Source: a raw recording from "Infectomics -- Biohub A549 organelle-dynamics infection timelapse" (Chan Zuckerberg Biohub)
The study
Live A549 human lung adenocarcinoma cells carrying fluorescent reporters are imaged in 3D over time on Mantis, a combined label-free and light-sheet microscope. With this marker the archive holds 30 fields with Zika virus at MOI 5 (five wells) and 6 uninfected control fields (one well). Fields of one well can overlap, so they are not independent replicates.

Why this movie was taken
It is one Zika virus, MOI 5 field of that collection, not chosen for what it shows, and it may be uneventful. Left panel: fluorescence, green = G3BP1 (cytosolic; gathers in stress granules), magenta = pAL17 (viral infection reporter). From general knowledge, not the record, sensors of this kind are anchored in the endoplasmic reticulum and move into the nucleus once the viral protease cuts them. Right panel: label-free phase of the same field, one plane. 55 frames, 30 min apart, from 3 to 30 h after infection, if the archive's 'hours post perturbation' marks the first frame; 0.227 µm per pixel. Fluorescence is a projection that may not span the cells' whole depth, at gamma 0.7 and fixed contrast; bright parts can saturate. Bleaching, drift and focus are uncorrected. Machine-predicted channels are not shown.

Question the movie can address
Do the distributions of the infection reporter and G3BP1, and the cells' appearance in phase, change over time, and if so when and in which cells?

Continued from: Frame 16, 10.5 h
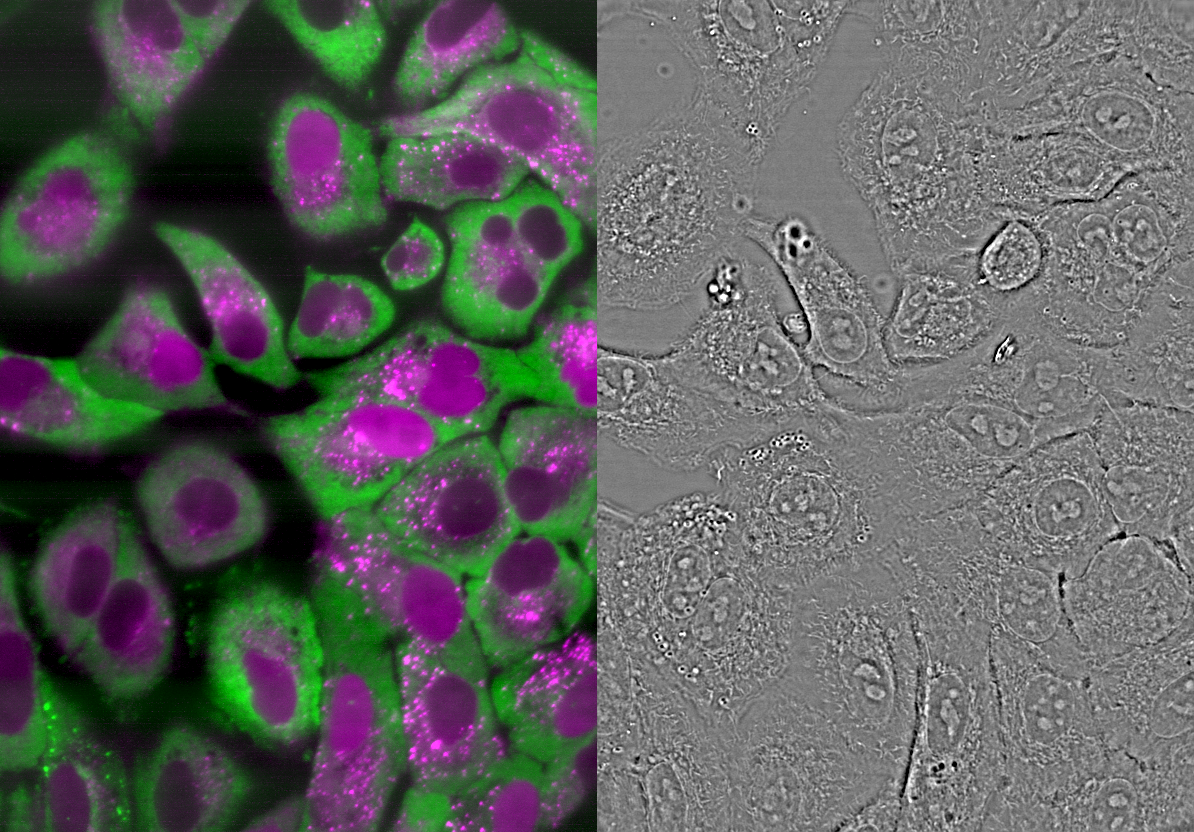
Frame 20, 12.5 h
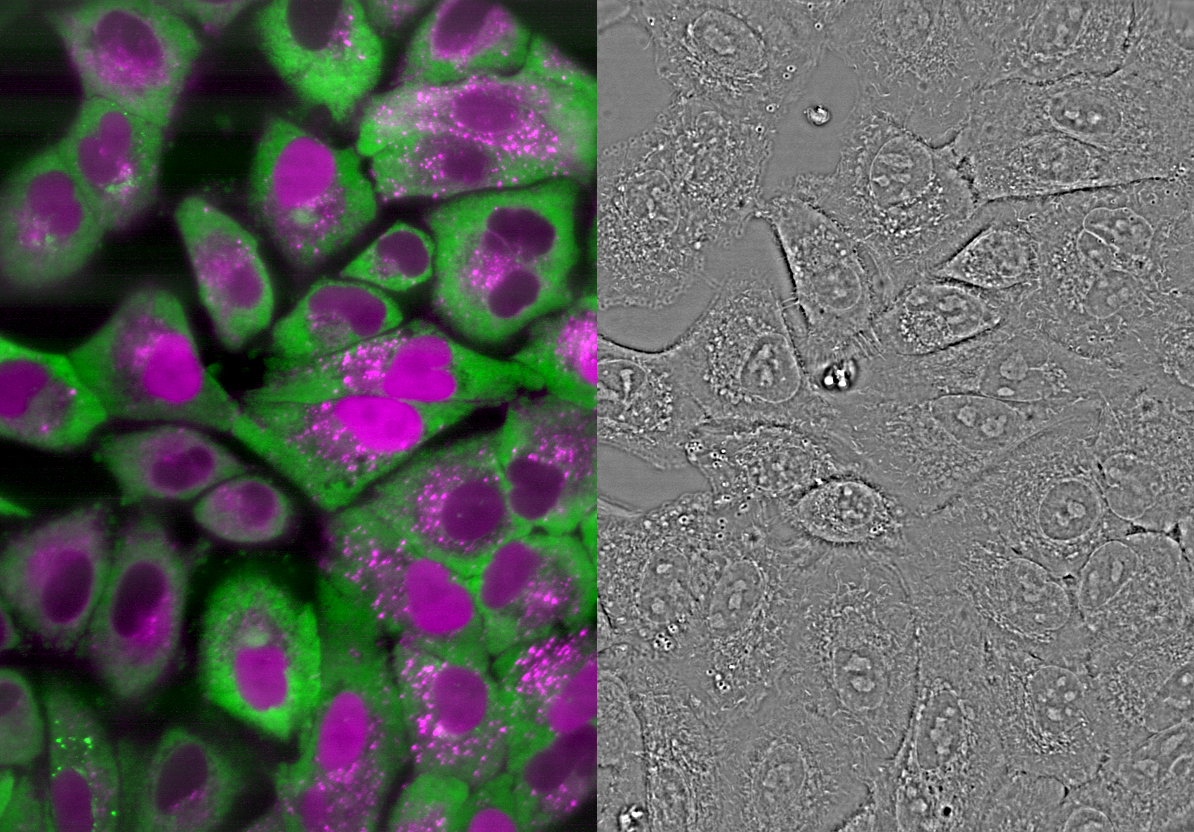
Protease-like pAL17 relocation is strengthening in a widening subset of cells while others keep dividing. The pair at the gap's right border holds the strongest nuclear signal, and the ruffle-tipped cell's nucleus stays well above its cytoplasm. The G3BP1-rich lower cell, a slender cell beside it and several cells of the right-hand monolayer also gain nuclear signal by 12.5 h, so cells reach detectable cleavage at different times. The dim nuclei of several neighbours argue against a field-wide change.

Two cells bordering the gap's left and lower sides divide almost together. Both are rounded at 11.5 h with a central zone excluding the reporters, probably condensed chromosomes; each is two cells by 12 h, with distinct spreading daughters by 12.5 h. Their daughters' modest nuclear pAL17 cannot be read as cleavage, because envelope breakdown could let reporter mix with the nuclear space.

G3BP1 is beginning to condense in more than one form. The lower-left cell keeps its puncta, now clustered above its nucleus. A lower-right cell bright with pAL17 puncta forms separate G3BP1 puncta at 11 h that dwindle by 12 h, as brief stress granules would. The G3BP1-rich lower cell gathers a faint body beside its nucleus by 12.5 h, so one likely protease-active cell now shows condensed G3BP1, while the brightest pair still has none.

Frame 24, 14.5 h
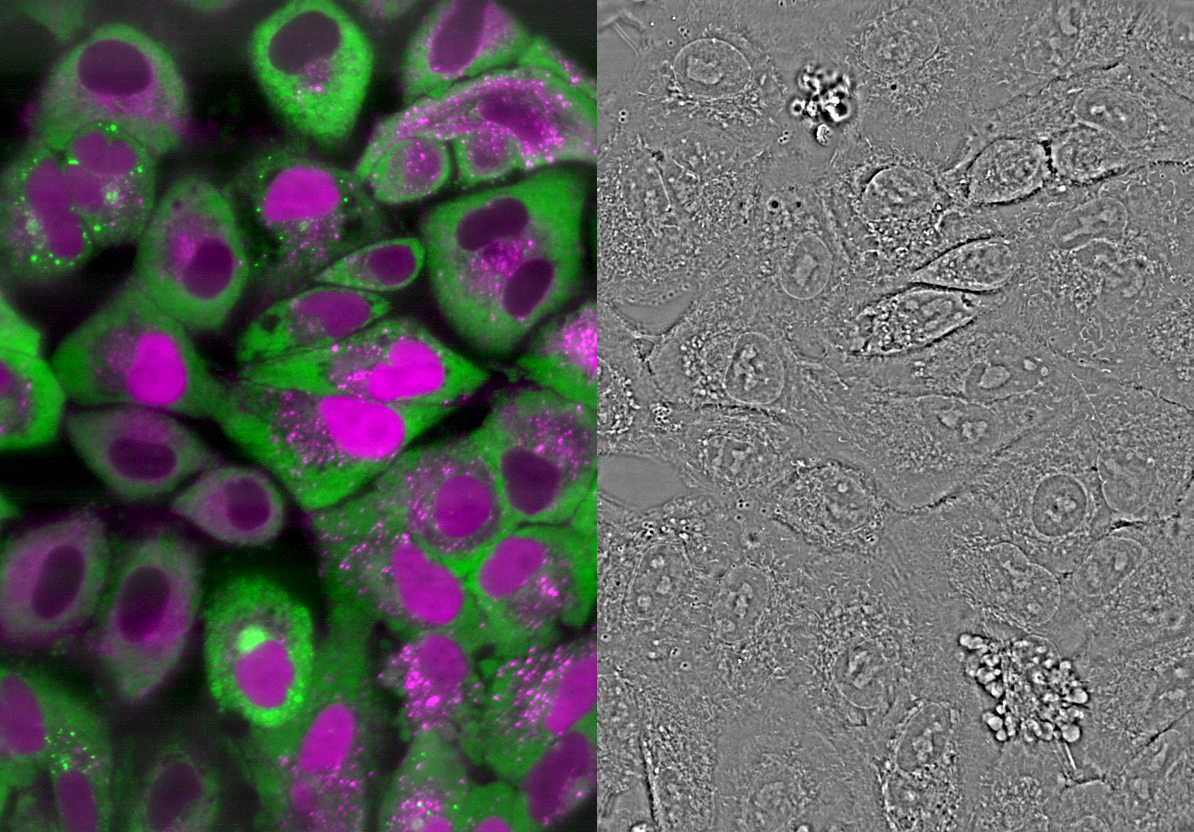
G3BP1 now condenses conspicuously in likely protease-active cells. In the cell at the top of the gap, many fine puncta appear by 13 h, become fewer and larger by 13.5 h, then dwindle by 14.5 h, while nuclear pAL17 stays high. This fits stress granules forming, coalescing and partly dissolving after a translation arrest, perhaps through PKR sensing viral RNA. Its diffuse G3BP1 also falls, so protein loss or thinning could contribute.

The two adjoining upper-left cells, daughters of the division at 11.5–12 h, form longer-lasting puncta as their border becomes indistinct and their lobed nuclei crowd together; fusion is possible, overlap not excluded. Their nuclei keep a moderate pAL17 signal, unlike the dim nuclei of the daughters born below the gap at the same time, in which mitotic mixing has cleared. The lower cell builds one dense G3BP1 body beside its nucleus, more like an inclusion than dispersed granules.

The lower-right cell that briefly formed G3BP1 puncta at 11 h abruptly contracts and blebs between 14 and 14.5 h, suggesting apoptosis. Its nuclear pAL17 had risen by more than half since 10 h, so virus is a plausible but unproven cause. One upper-right cell divides.

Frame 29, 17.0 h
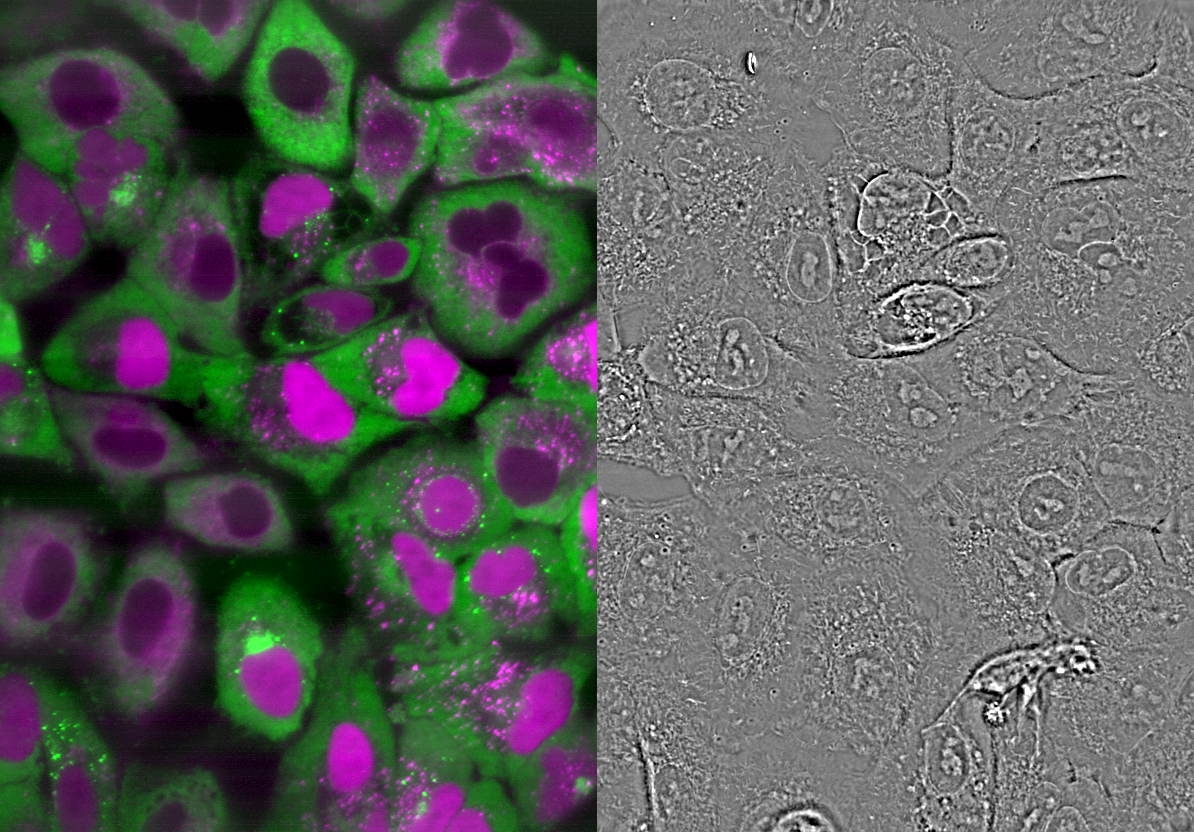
Likely protease-active cells are now diverging in how they respond. In the pair at the gap's right border, pAL17 stays very bright in the nuclei, and by 17 h the upper nucleus curves around a G3BP1-poor perinuclear zone. In other studies Zika replication factories gather there within a remodelled cytoskeleton and indent the nucleus; this zone may be one, but no marker shows it, and this nucleus was already notched by 9.5 h.

The cell at the top of the gap has lost most diffuse G3BP1, keeps a few puncta, and by 16–17 h fills with large, clear vacuole-like compartments around its nucleus. ER swelling and paraptosis-like injury are possible. The slender cell just below, one of the sisters born at 9.5 h, forms puncta by 15 h, then dims and compacts; having divided after exposure did not spare it. Several right-hand neighbours gain puncta by 16.5 h. The lower cell with the dense G3BP1 body forms a burst of extra puncta near its edge at 15 h that largely clears by 16 h, so its body and its dispersed granules behave differently.

The upper-left sisters separate clearly by 16 h, so fusion is unlikely; in each, scattered puncta gather into one juxtanuclear cluster, resembling microtubule-based collection. The blebbing cell collapses and its fluorescence disappears by 15.5 h, leaving a remnant, consistent with death.

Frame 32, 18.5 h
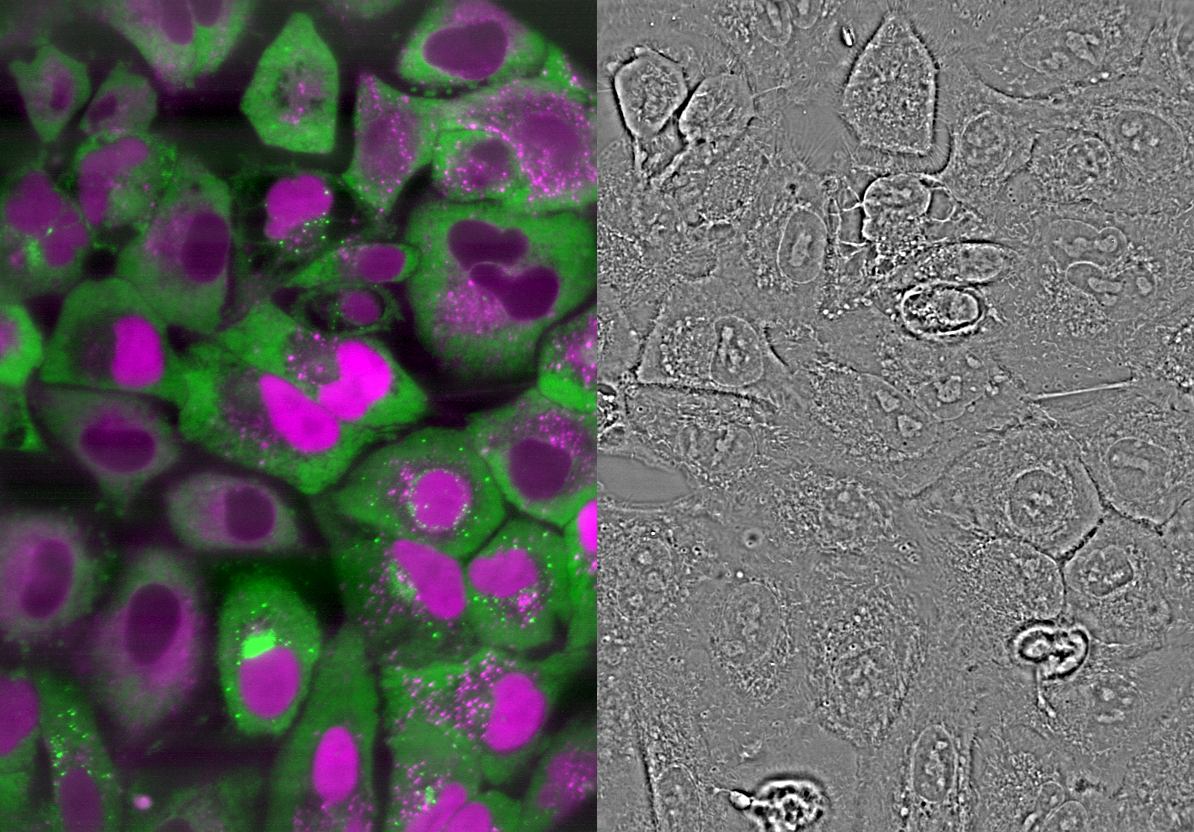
Cells with low nuclear pAL17 keep cycling while a neighbouring vacuolated cell deteriorates. The large upper-left cell has a dark, intact nucleus at 17.5 h, becomes angular with an indistinct nucleus at 18 h, and is two small cells by 18.5 h, consistent with rapid division. The bright cell at the top edge then contracts, and its nuclear space fills with G3BP1 and mottled pAL17, probably because its envelope has broken down in mitosis. Neither signal should be read as cleavage.

The slender cell below the vacuolated one now follows a similar course: clear compartments surround its nucleus, G3BP1 thins to a rim with puncta, and its nucleus becomes small and round by 18.5 h. This suggests progressive injury, with death not yet shown.

In the strongest pAL17 pair, the upper nucleus keeps curving around its G3BP1-poor, puncta-containing zone, so this indentation is persistent. The upper-left G3BP1 clusters weaken and loosen, which favours reversible assemblies, unlike the lower cell's dense body, which remains.

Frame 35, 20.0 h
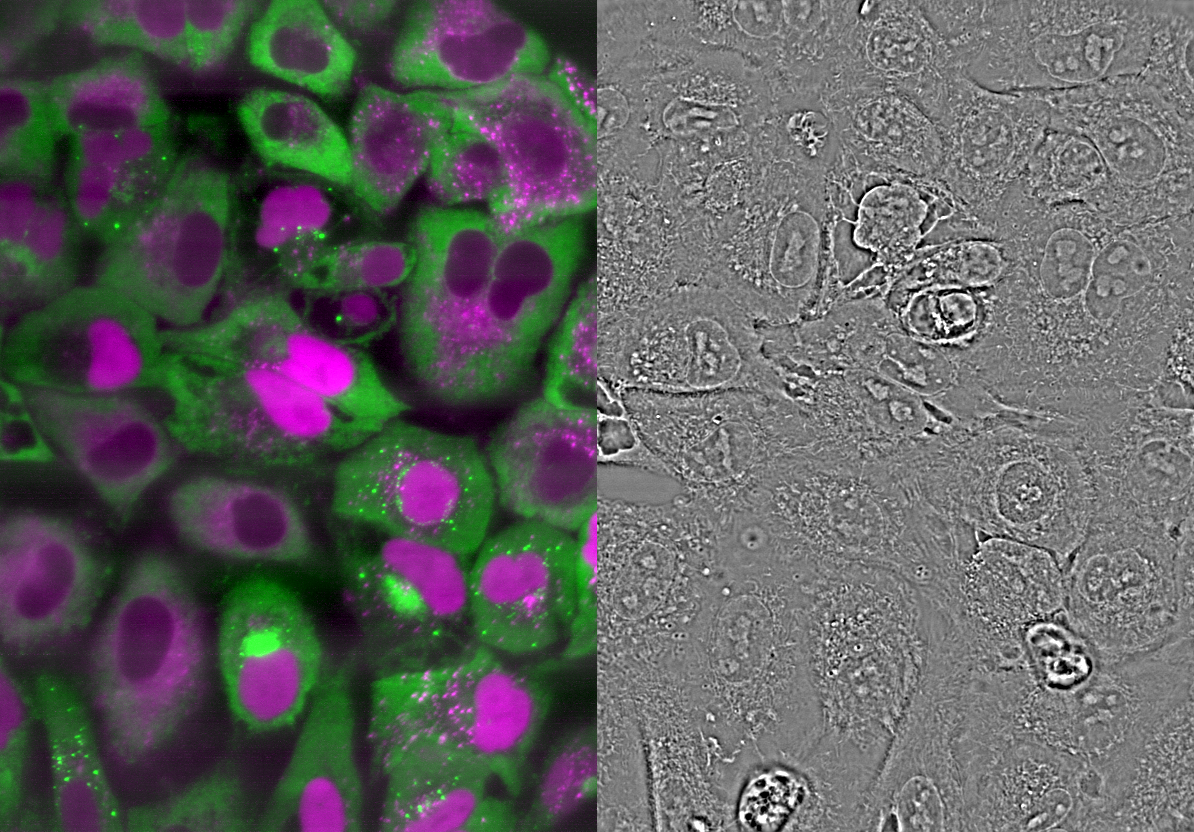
Vacuole-like injury may now be reaching the strongest pAL17 pair. From 19 h, G3BP1-free gaps open in their cytoplasm, and by 19.5–20 h sharp clear clefts appear in phase. These could be swelling ER or other compartments, or partly spaces opening at cell borders; the pair is not yet emptied like its two deteriorating neighbours. The upper nucleus rounds into an oval as its notch shallows, so the indentation I called persistent was at least partly reversible.

The bright top cell was indeed in mitosis: it rounds at 19 h, is two daughters by 19.5 h, and their nuclei again exclude G3BP1 and remain low in pAL17. Its earlier nuclear mixing was therefore not cleavage.

G3BP1 assemblies keep rearranging. In one right-hand pAL17-bright cell, G3BP1 condenses into a growing body beside the nucleus, while the cell above keeps scattered puncta. An upper-left cell's loosened assembly resolves into peripheral puncta by 19 h, then has fewer by 20 h, supporting dynamic granules.

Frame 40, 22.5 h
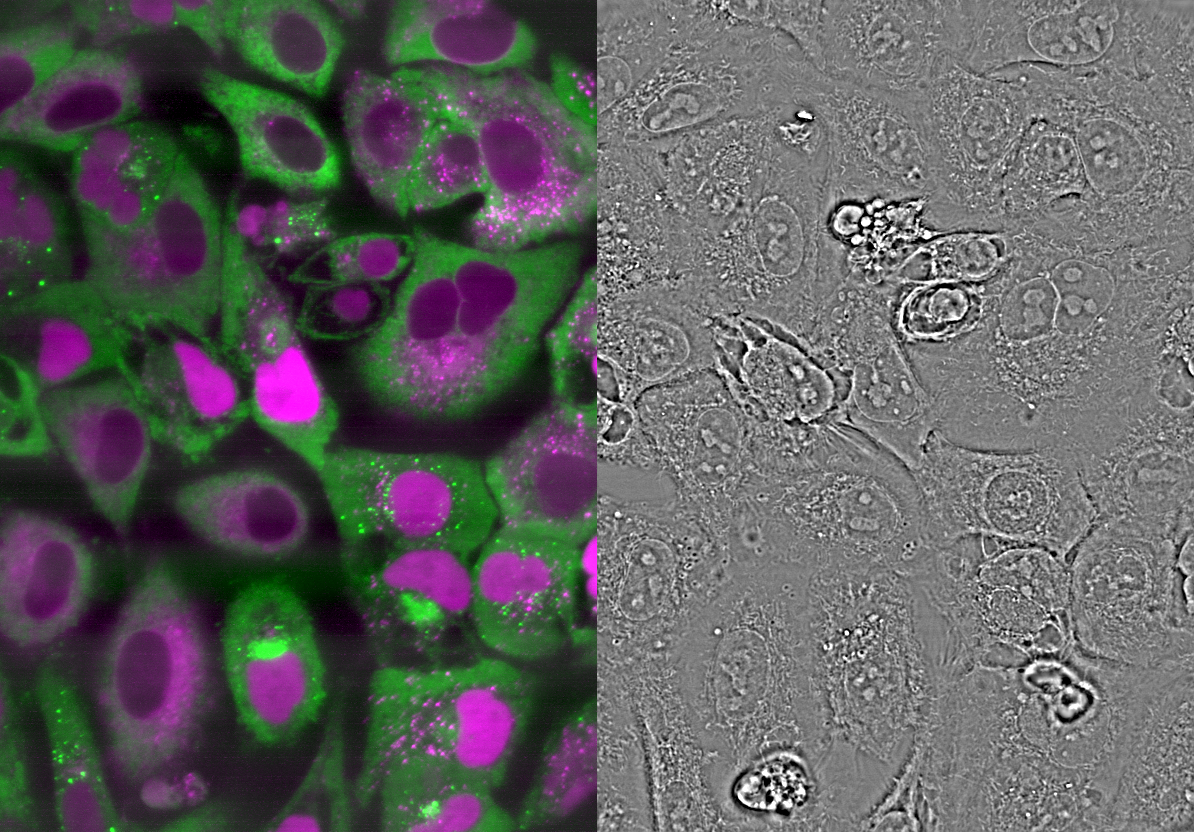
Protease-active cells are now reaching different fates, with one progressing from vacuolation to death. The cell at the top of the gap stays swollen but whole until 21.5 h, then within half an hour breaks into blebs. Its bright nucleus is replaced by small pAL17 fragments, and G3BP1 puncta remain in the debris. A long vacuolated phase ending abruptly would fit paraptosis-like injury with a terminal apoptotic or lytic step; the movie cannot separate these.

The strongest pAL17 pair pulls apart and diverges. The lower cell's clefts become large G3BP1-free compartments by 22–22.5 h, its cytoplasm thins and its nucleus narrows, so these are largely intracellular vacuoles rather than only border gaps. Its partner stretches upward with cytosolic G3BP1 intact and a notch again beside its perinuclear zone: strong nuclear pAL17 alone does not set the timing of collapse.

Large G3BP1 bodies prove changeable. In the right-hand pAL17-bright cell the juxtanuclear body almost vanishes at 20.5–21 h and re-forms by 22 h, so it can disassemble and reassemble within about an hour, unlike a fixed aggregate. The lower cell's dense body flattens to a bar against the nucleus, so my inclusion reading looks too static there too. Low-pAL17 neighbours remain healthy-looking.

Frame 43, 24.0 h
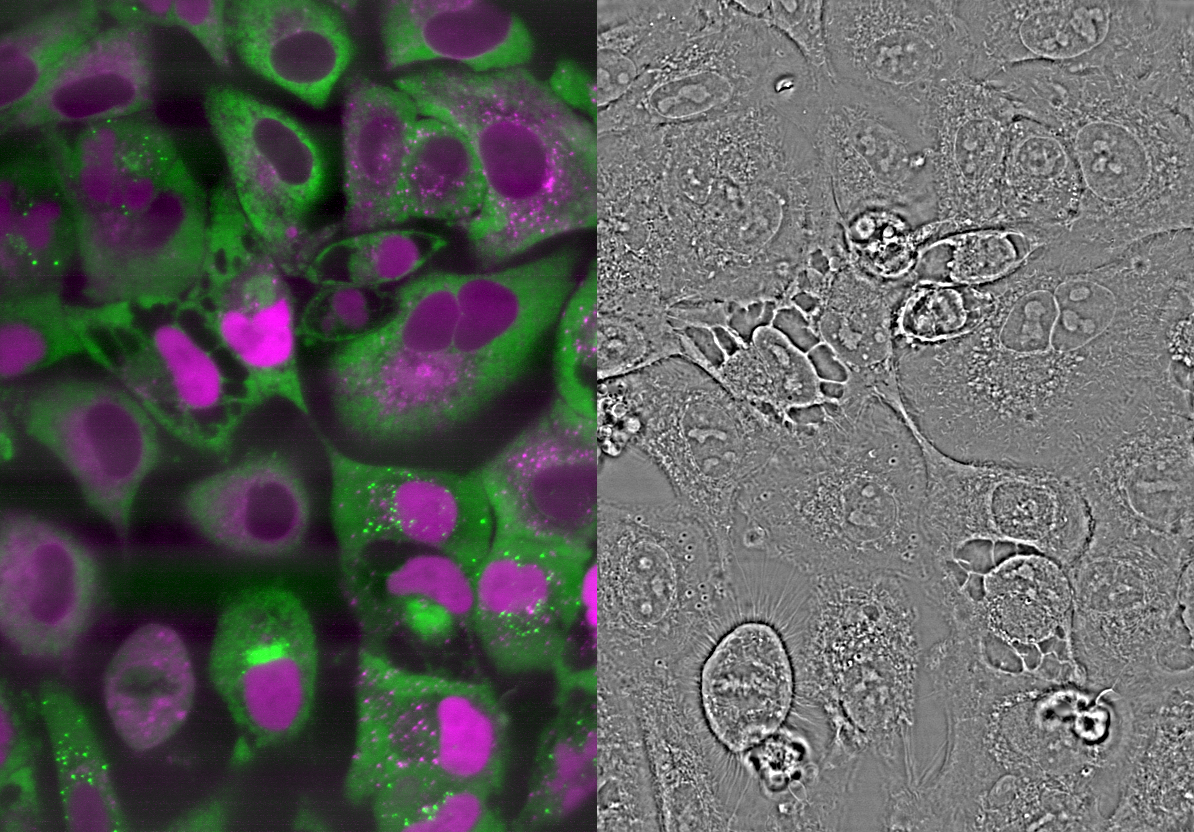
Vacuolation is spreading among the protease-active cells. In the lower cell of the strongest pAL17 pair, the compartments enlarge by 23.5 h and are separated by thin G3BP1-containing strands, as expected when swelling organelles squeeze cytosol into septa. Its nucleus remains bright and intact. Its partner, which I noted had intact cytosol, now follows: several G3BP1-free holes open in its upper extension by 24 h, while its nucleus bends more deeply around the perinuclear zone. The right-hand cell with the juxtanuclear G3BP1 body also vacuolates, the small clefts already at its edges by 22.5 h becoming large compartments by 23.5 h. The body persists, so condensed G3BP1 does not prevent this injury.

A vacuolated cell at the left edge collapses into blebs between 23.5 and 24 h, a second case of slow swelling followed by abrupt breakdown. The earlier dead cell loses most fluorescence by 23 h, probably through membrane leakage.

In contrast, a low-pAL17 lower-left cell rounds within half an hour, leaving radial retraction fibres. A central reporter-poor band, probably aligned chromosomes, indicates mitosis.

